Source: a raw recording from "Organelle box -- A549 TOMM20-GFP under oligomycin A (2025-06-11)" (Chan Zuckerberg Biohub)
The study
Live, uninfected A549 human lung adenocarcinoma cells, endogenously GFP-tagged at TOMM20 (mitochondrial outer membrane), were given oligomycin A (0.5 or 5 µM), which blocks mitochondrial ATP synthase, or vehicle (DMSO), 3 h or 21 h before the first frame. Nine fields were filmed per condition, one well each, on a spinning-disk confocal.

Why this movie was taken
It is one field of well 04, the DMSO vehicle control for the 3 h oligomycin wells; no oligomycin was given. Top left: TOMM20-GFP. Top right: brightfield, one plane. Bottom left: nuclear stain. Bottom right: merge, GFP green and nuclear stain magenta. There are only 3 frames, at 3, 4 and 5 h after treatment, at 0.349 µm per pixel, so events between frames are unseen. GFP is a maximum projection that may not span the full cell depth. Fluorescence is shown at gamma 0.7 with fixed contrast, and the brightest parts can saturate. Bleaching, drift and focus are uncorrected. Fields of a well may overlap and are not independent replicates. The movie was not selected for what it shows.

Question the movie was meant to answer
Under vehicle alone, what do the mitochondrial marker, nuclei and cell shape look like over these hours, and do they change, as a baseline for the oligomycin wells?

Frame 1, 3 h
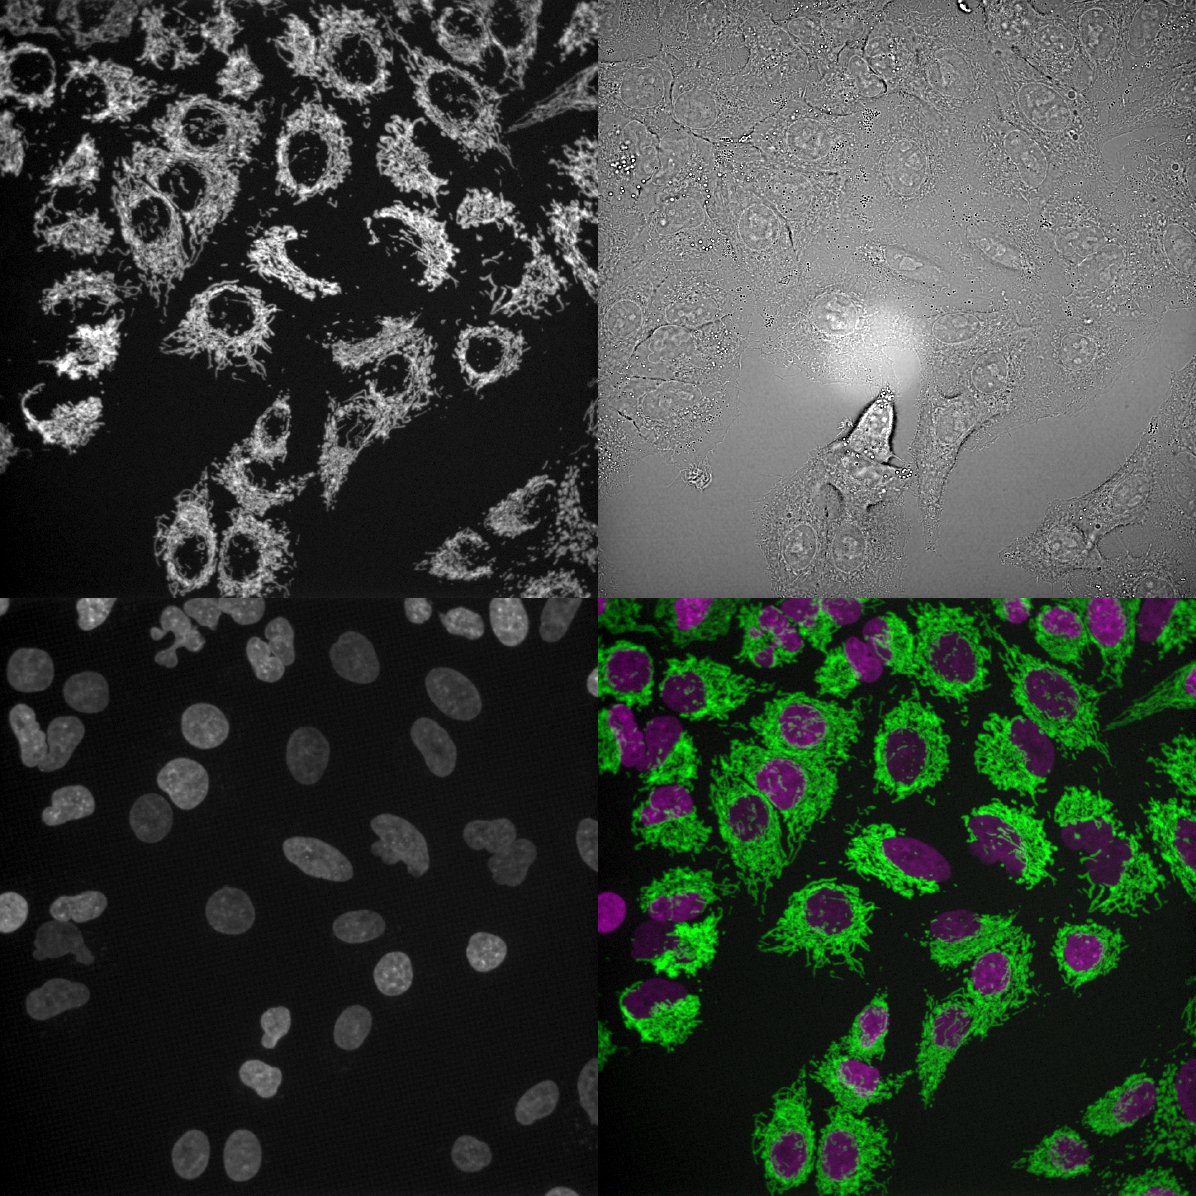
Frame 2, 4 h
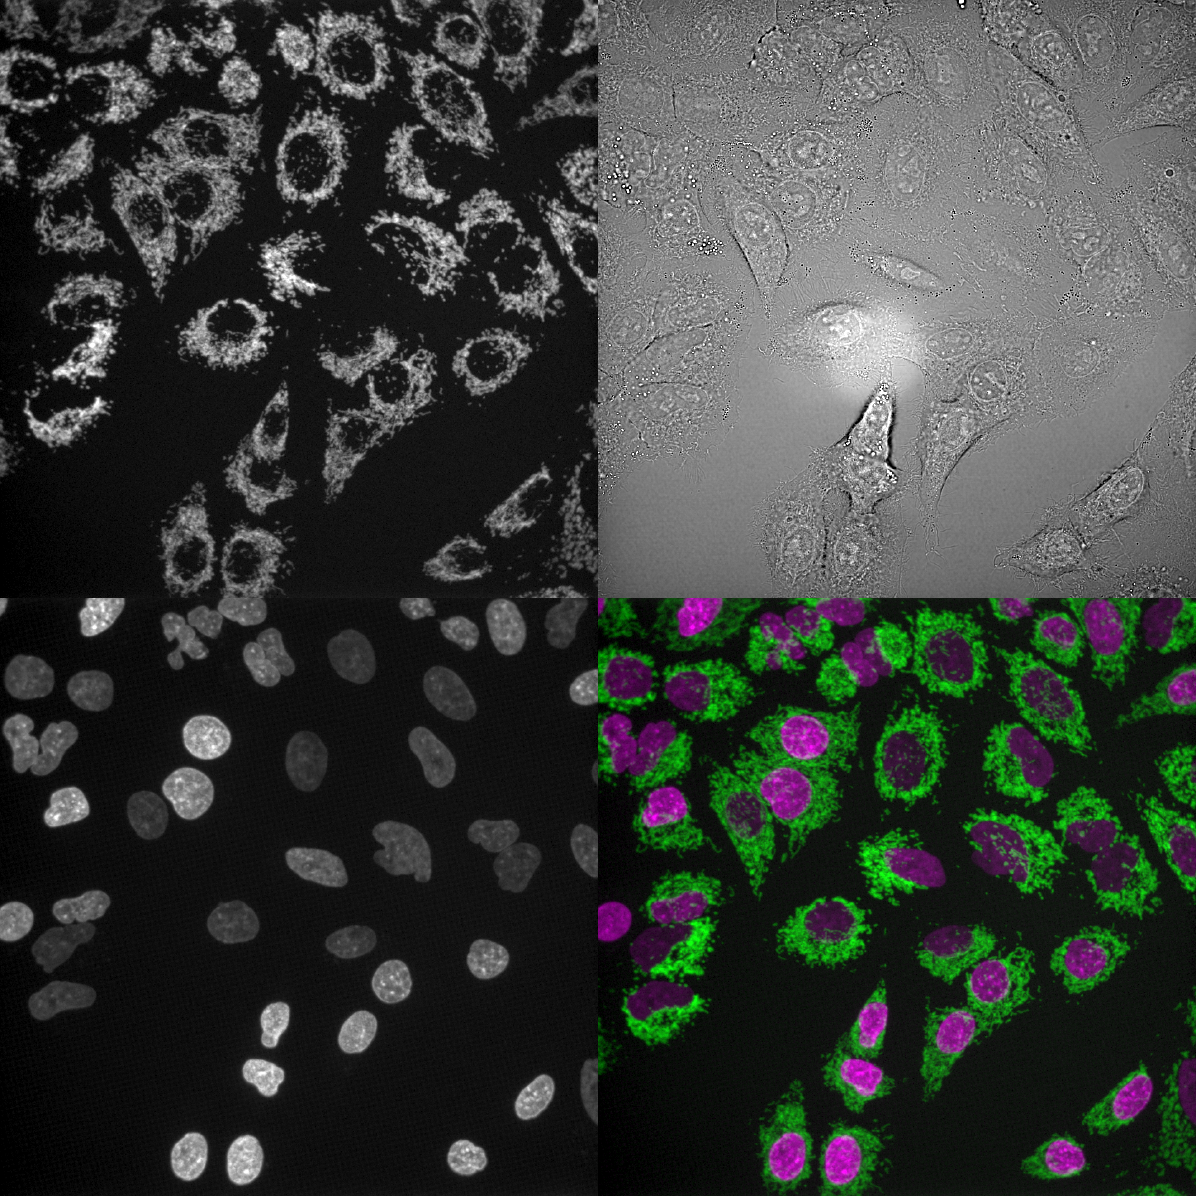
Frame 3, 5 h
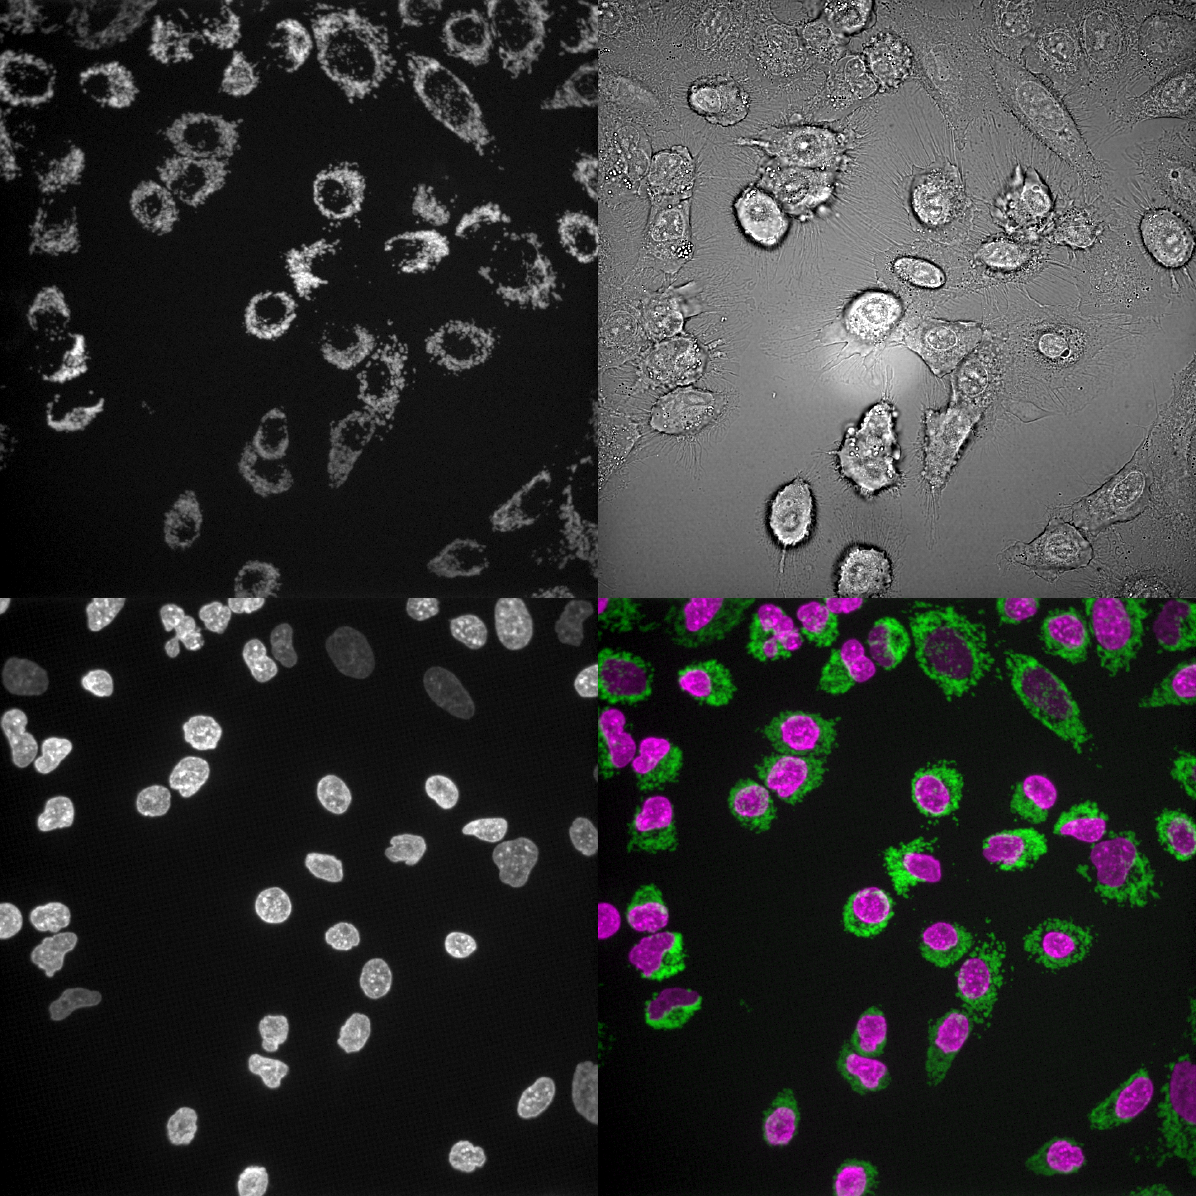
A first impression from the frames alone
Vehicle-only cells pass from tubular mitochondria, to fragments in still-spread cells, to collective retraction. Seen: long tubules at 3 h, rods and dots in many still-spread cells at 4 h, then retracted cells with fibres and perinuclear mitochondrial collars at 5 h. Known: fragmentation can follow DRP1-driven fission under many stresses, and loss of adhesion or rise in contractility retracts cells. Inference: a shared stress acted, and mitochondria responded before gross shape did. Softer focus at 4 h and the one-hour gaps limit the ordering. The notes report that a field from the other DMSO well and one low-dose oligomycin field retracted less, so a cause specific to this well is plausible.

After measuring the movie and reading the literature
Solvent-only control cells pull in during filming
In one field given only the solvent, 14 of 21 tracked cells pulled in over two hours of filming, and their mitochondria probably shortened too, but a test of whether mitochondrial change came first and foretold the pulling-in gave no support, and the cause was not tested.

The tests that would settle cause and order, an unilluminated field, varied light and dye, and minute-scale stacks, cannot be run on this dataset, and the one ordering test that could be run did not support the first reader.

What is seen: A549 cells given only DMSO are not a quiet baseline here. Between 3 and 5 h, 14 of 21 tracked cells lose more than a fifth of their mitochondrial radius. Dimming may exaggerate that number, but brightfield independently shows rounded bodies with fans of retraction fibres. The nuclear stain more than doubles.

Were mitochondria already shorter at 4 h? Probably, in many cells. Long tubules give way to rods by eye, and filament coherence falls in 14 of 21 cells (0.442 to 0.416, p=0.05). The 4 h frame is softer, but artificial blur and dimming raise this measure, so defocus is unlikely; a visibly punctate oligomycin field scores 0.384. A maximum projection of thickening cells could still contribute, seven cells do not fall, and the value is not lower at 5 h.

Did shortening come first? Not established. At 4 h some margins are already withdrawn with short fibres. In 75 tracked cells from three well-04 fields, coherence loss did not predict retraction (rho 0.18, p=0.11). In the low-oligomycin field coherence fell most, yet 2 of 29 cells retracted by 5 h. These tests have limited power, and no frames follow 5 h.

How general? Within well 04 retraction was 14/21, 10/26 and 3/30; in the other DMSO well 3/20, low oligomycin 2/29, high oligomycin 17/24. Fields sharing medium differ, which favours a per-field cause such as illumination. All three well-04 fields show rising nuclear stain, while the well-01 field is flat, which favours stress to the whole well. Either or both fit; light dose and dye are unrecorded. Nuclear brightening does not track mitochondrial change or retraction consistently, which weakens any single-damage account.

What is known: the nearest paper opened states that subtle mitochondrial changes can appear before whole-cell phototoxic signs; illumination-induced force relaxation before shape change and blue-light Drp1-dependent fission are in print. No paper on this dataset was found in one search. What is left is a caution for users: shape and mitochondrial readouts from this vehicle well drift during filming and vary by field, so oligomycin comparisons need per-field baselines and end-point-only wells.

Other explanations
1. Stress specific to well 04 (evaporation, temperature, pH, handling, dye loading), about 30%. For: nuclear mean intensity rises in all three well-04 fields (2.46, 2.10, 1.49x) but is flat in well 01 (1.01x) and nearly so in well 05 (1.10x). Against: one well-04 field barely retracts (3/30). May act together with light.
2. Mitochondrial fragmentation as an early step that leads to retraction (the reader's ordering), about 5%. For: median radius at 4 h is still 0.96 of frame 1. Against: in 75 well-04 cells the 3-4 h coherence change did not predict retraction (rho 0.18, p=0.11; 27 retracted cells -0.020, the others -0.022, p=0.87). The best case against is well 05: the strongest coherence fall (0.431 to 0.387) with only 2/29 cells retracting by 5 h. Low power and no later frames, so not excluded.
3. Imaging artefact behind the apparent shortening, about 10%. Simple blur and dimming move the measure the wrong way, but a maximum projection of a thickening cell overlays tubules and could lower coherence; this was not testable without the z-stack. It would not explain brightfield retraction.
4. DMSO itself, about 5%. Against: field-to-field difference in one well, and a milder 21 h DMSO field.

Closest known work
Nearest: PMC11853634 (opened in excerpts). Excitation light reshapes mitochondria in dyed fibroblasts, and the text says subtle changes, including mitochondrial ones, can be observed before whole-cell phototoxic signs. Same: the general order proposed here. Differs: red mitochondrial dyes, pearl-necklace shape.
PMC4686977 (opened in excerpts): illuminated fibroblasts relax force within seconds; morphological change (spread area, blebbing and edge retraction were scored) was not seen for 15-30 min. Differs: 540-585 nm light, no mitochondria.
PMC6277708 (opened in excerpts): 450 nm light for 12 h fragments mitochondria in R28 cells, prevented by Drp1 inhibition. Differs: LED light, retinal cells.
PMC10329692 (opened in excerpts): ethanol stress gives shrinkage, retraction and mitochondrial fragmentation in neuronal cells. Differs: chemical stress.
PMC8718804, PMC11468280, PMC3599614, opened in excerpts: blue-light effects on motility; Hoechst and light limits; nuclear dyes in repeated imaging.
What is left as new: only that it happens in this vehicle well, which matters to users of the dataset.

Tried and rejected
Skeleton length: rises as cells compact. Object elongation: falls with blur alone, so it cannot separate focus from shortening (both). Brightfield local deviation as a spread measure: median insensitive to retraction. Field edges as a double-exposure signature: no consistent pattern; in main and well 05 early nuclear brightening is stronger lower in the field (rho 0.57, 0.67), not in the others. Nuclear brightening as a predictor of coherence loss: opposite sign in main, null in the other well-04 fields. Nuclear brightening as a readout of the same damage everywhere: in well 06 integrated nuclear signal falls to 0.70 while 17/24 cells retract. Dye-efflux failure: untestable here.

